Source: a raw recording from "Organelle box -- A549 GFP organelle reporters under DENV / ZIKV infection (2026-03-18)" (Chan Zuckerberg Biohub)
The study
Live human A549 lung adenocarcinoma cells, with one GFP-tagged organelle marker per well, were filmed every 6 hours on a spinning-disk confocal, either uninfected (two wells) or infected with Dengue or Zika virus. With this marker there are 18 uninfected, 9 Dengue and 9 Zika fields.

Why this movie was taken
It is one uninfected control field, from well B1, for comparison with the infected wells; it was not chosen for what it shows. Left panel: GFP-tagged MAP4, a marker for microtubules, as a maximum projection that may not span the cells' whole depth. Right panel: the same field in label-free phase, one plane, reconstructed from brightfield. Scale 0.353 µm per pixel. There are only 4 frames, at 0, 6, 12 and 18 h after the first, so cells can move, divide or detach unseen between them. Contrast is fixed across the set; GFP is shown with gamma 0.7, and the brightest parts can saturate. Bleaching, drift and focus are not corrected. Virtual-stain nucleus and membrane channels are not shown. Fields of one well may overlap and are not independent replicates.

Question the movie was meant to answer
Without virus, how do the cells and their MAP4 signal look over 18 h, and what, if anything, changes?

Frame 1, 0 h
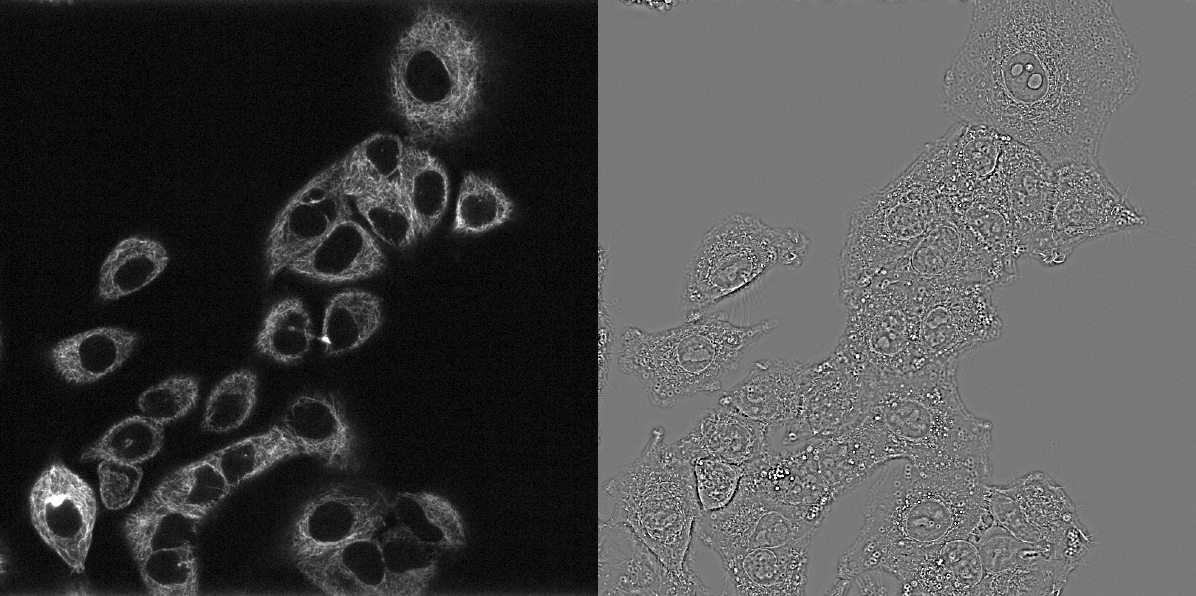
These A549 cells, an epithelial line from a lung adenocarcinoma, carry GFP on MAP4, a protein that binds along the microtubule wall and stabilises it. Microtubules are tracks for organelles and vesicles, help shape the cell, and are rebuilt into a spindle at each division. Flaviviruses also use this transport system, so this virus-free field shows what growth and division alone do to it over 18 h.

Most cells are in interphase: MAP4 decorates fine, curving filaments that wrap around nuclei from which it is largely excluded, and no cell shows a spindle. In phase, the cells are flat and spread, joined in an epithelial-like island with free edges and a few separate neighbours, so there is room to migrate and proliferate. Their footprints reach well beyond the MAP4 signal, probably because the projection misses thin, basal margins.

Two neighbours are linked by an intense MAP4 spot on a thin strand, probably a midbody, where bundled microtubules persist late in cytokinesis; if so, the population is cycling. One cell is much brighter, with a dense patch beside its nucleus, perhaps a microtubule-organising centre or simply high expression. Another is unusually large with prominent nucleoli, possibly polyploid. A single frame cannot settle these.

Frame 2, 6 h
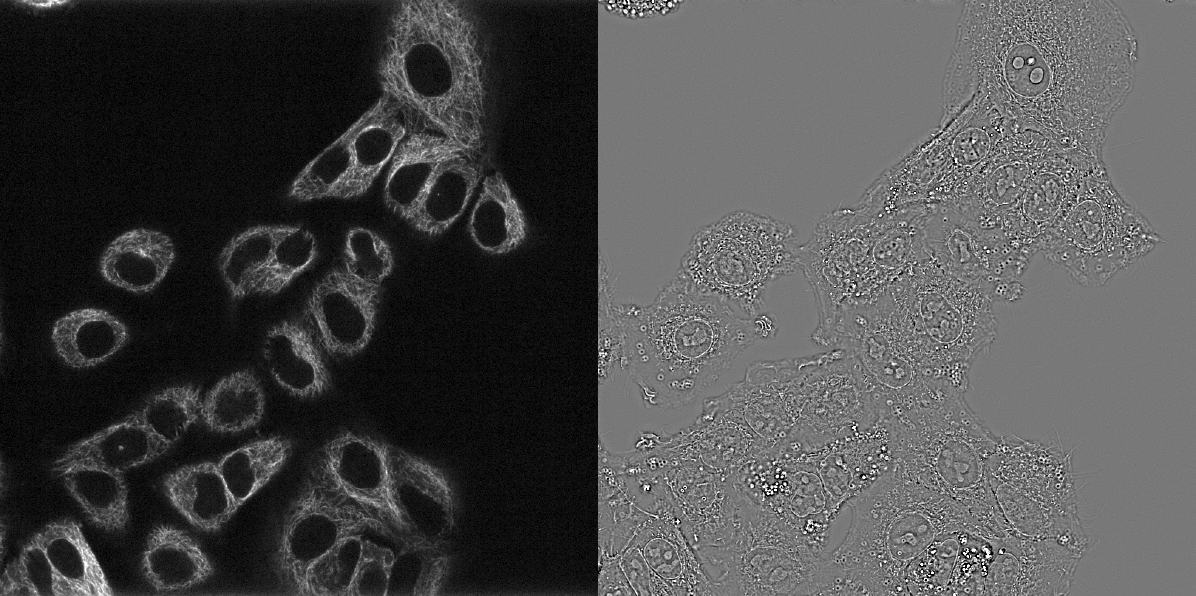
The uninfected island is remodelling by migration while its microtubules stay in interphase arrays: no spindle is visible, though six hours could hide a whole mitosis. The compact upper cluster has loosened into small groups, and phase shows these cells still in a continuous sheet, so they have probably rearranged without breaking contact. Near the lower-left edge, a compact cell whose filaments covered its centre at 0 h appears to have flattened, with an open array around a dark nucleus, as a cell does when it spreads.

The intense MAP4 spot is gone from the middle of the island, as expected if the midbody bundle was cut and dismantled, although I cannot match both sisters with certainty. The very bright cell is no longer recognisable; two closely apposed nuclei lie near its place, at the field border, in MAP4 about 1.5 times brighter than the field's average. They may be its daughters, but departure and the arrival of neighbours remain possible.

The large cell keeps its single nucleus and prominent nucleoli, while its filaments extend toward neighbours, through growth or a change in the captured depth. Refractile granules, perhaps lipid droplets or vacuoles, were already present at 0 h and have increased in a few cells whose filaments look intact. Such granularity therefore occurs without virus.

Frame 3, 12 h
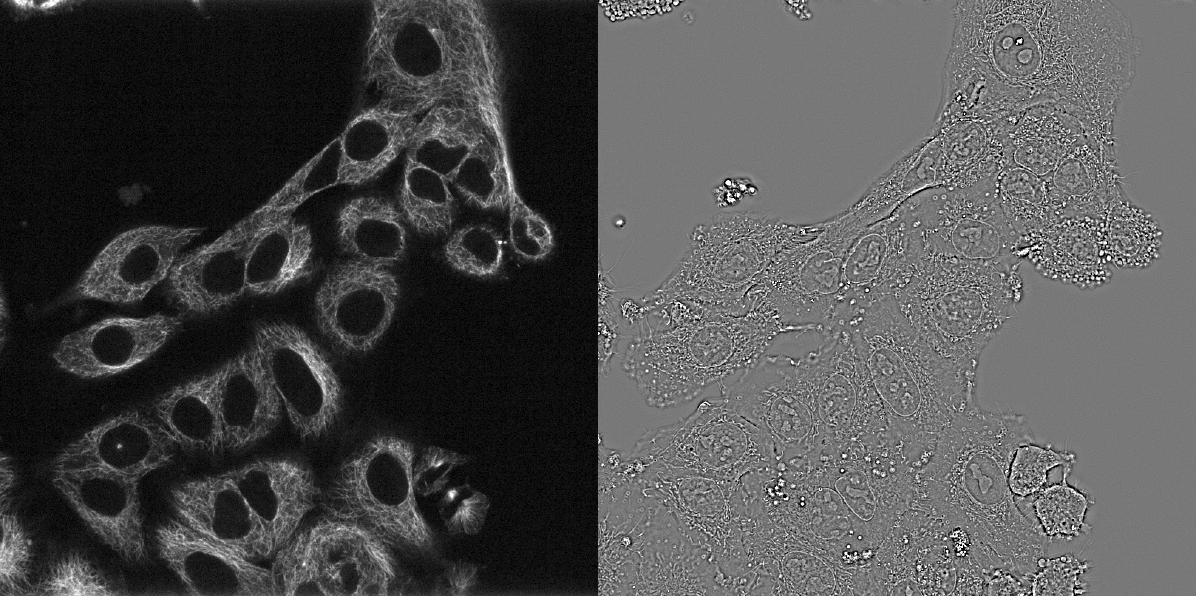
The uninfected cells are spreading and dividing. At the lower free edge, one large interphase cell has been replaced by two compact, rounded cells with narrow, dark nuclear profiles, an intense MAP4 focus where they meet and filaments fanning out on their far sides. This is the layout of late telophase or cytokinesis: a midbody bundle between the sisters while each rebuilds its own array. It makes a dying pair unlikely. Rounded neighbours at the bottom border may be another division, but are cut off. Near the upper free edge, two small profiles flank paired MAP4 spots where one cell lay before, as expected for bundles on either side of a midbody. Both are heavily granular, so stress cannot be excluded. A small granular clump with faint, structureless MAP4 on bare substrate is probably a dead fragment.

Elsewhere, interphase arrays fill broader areas, but much of this gain may reflect a different captured depth: MAP4 covers a larger share of the cell footprint, and the same step occurs at this time in other control fields. The two cells at the other margin have elongated, while the sheet has spread toward them; neighbouring sheet nuclei moved about 10 µm, theirs only about 2 and 6 µm. The formerly granule-packed pair has fewer granules while its filaments fan outward, so granularity here appears reversible. A small MAP4 spot over one nucleus persists from 6 h; it may be a retained midbody remnant or a centrosome above or below the nucleus.

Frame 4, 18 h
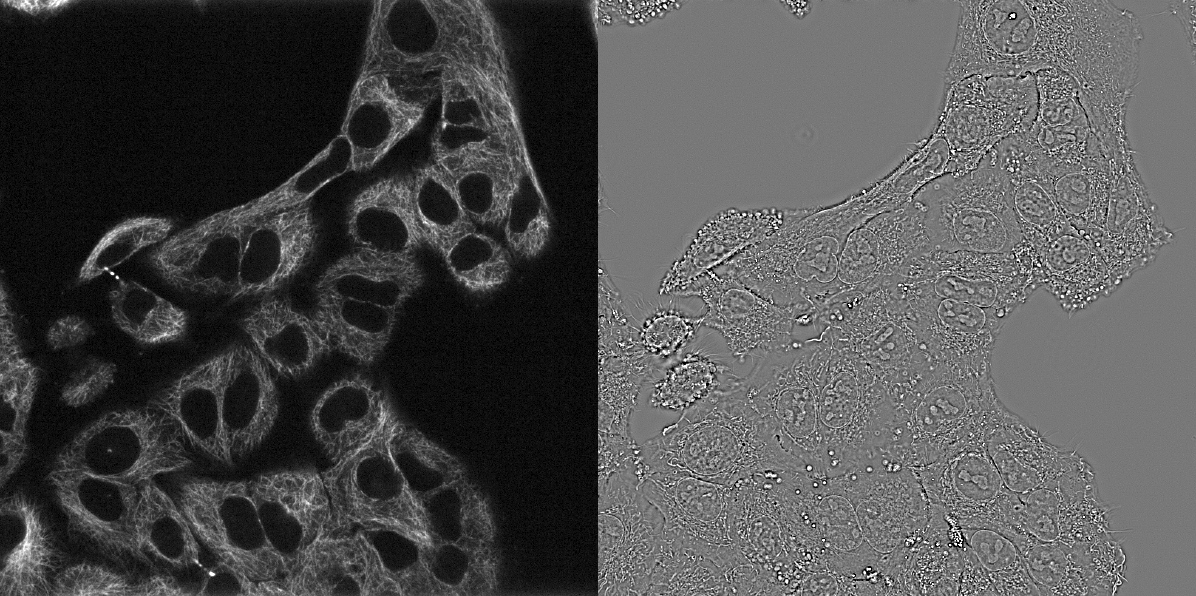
Division now stands out in this uninfected sheet. At the left margin, where two interphase cells lay at 12 h, four profiles are present. Two are joined by a beaded, MAP4-rich strand, almost certainly an intercellular bridge whose bundled microtubules have not yet been cut. The other two are compact and rounded with short, dim arrays, and fine processes radiate from them onto the substrate, as when a spread cell rounds but stays attached. They may be daughters of the second cell, but no bridge joins them, so arrivals or detaching cells remain possible. A second bright bridge lies near the bottom. A mid-sheet cell and one beside the large cell have each been replaced by two closely apposed nuclei, the second pair with a bright MAP4 spot at its edge. These are probably two more divisions, though nuclear division without cytokinesis would look similar.

The rounded pair at the lower edge has apparently flattened into spread cells with interphase arrays, and its focus is gone, which supports daughters completing cytokinesis. The upper-edge pair has also spread and lost its spots, despite persistent granules. The large cell has not divided; a dense band of filaments still runs along its free flank.

No spindle was caught in four frames, yet bridges recur and arrays re-form. Without virus, MAP4 thus changes with the cell cycle and cell spreading, though captured depth also affects how broad the arrays look. There is no sign of general microtubule collapse.

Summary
In these uninfected A549 cells, MAP4 binds along microtubules that wrap around the nucleus and is rearranged as cells divide, spread and migrate. At 0 h nearly all cells carry interphase arrays, with one probable midbody between mid-island neighbours; by 6 h its spot has gone and the upper cluster has loosened without clearly breaking contact. At 12 h one lower-edge cell has become a rounded pair with a MAP4 focus where they meet and filaments fanning out behind, as in late cytokinesis; a smaller pair lies at the upper edge. By 18 h both have apparently spread with interphase arrays, while a beaded bridge has formed at the left margin, another lies near the bottom, and two cells have given way to paired nuclei. Nuclear profiles and rounded cells rise by eye from about 25 to between 35 and 40. Division probably drives much of this, although cells also cross the field edges. The cell footprint in phase grows from about 53% to 67% of the field, so the sheet expands by proliferation and spreading. No spindle was caught, and six-hour gaps hide most of each mitosis.

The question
The movie answers it partly. Across all four frames, cells without virus keep filamentous MAP4 arrays around dark nuclei, with no general collapse, bundling or loss. The area filled by MAP4 roughly doubles, from 21% to 41% of the field, faster than the footprint. Part of this is probably a change in captured depth, because the largest step, from 6 to 12 h, recurs in three other control fields from both wells. Local bright foci come and go, apparently with late cytokinesis (0, 12 and 18 h). Granules are present in some cells throughout and increase in a few, and two cells are rounded and dim at 18 h, so neither feature by itself indicates infection. One probable dead fragment appears at 12 h. Lineages, mitotic timing and rates of death remain unclear. Captured depth and saturation at bright spots prevent firm claims about MAP4 amount. One field cannot represent the control population, although another field of this well does show spindles, or show what the viruses do.

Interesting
1. A MAP4 spot lies over the nucleus of an apparently undivided lower-left cell at 6, 12 and 18 h, and in a similarly placed cell at 0 h. Its MAP4-free nuclear profile grows from about 118 to 257 µm², more than the rise in the other nuclei, though captured depth contributes. The spot could be a retained midbody remnant, which other cells can keep after division [PMC7525647], or a centrosome. Persistence is fairly sure, identity is not; z-stacks with pericentrin and MKLP1 staining would decide.

2. Several MAP4 profiles hold two closely apposed nuclei, and the giant cell shows no division in 18 h. The paired nuclei may be sisters that stay together, or binucleate cells from failed cytokinesis. The giant cell's nucleus is about twice the median profile at 0 h, but some ordinary cells match it by 12 h, so polyploidy is only a guess. A membrane marker, DNA content measurement and imaging every few minutes would test this.

3. By 12–18 h, cells along the concave upper-left edge are stretched, with microtubules running along it, and a dense band follows the giant cell's free flank. The alignment is moderately clear. Tension, perhaps from an actin cable, is a guess; imaging F-actin, cutting the edge with a laser or inhibiting myosin II would test it.

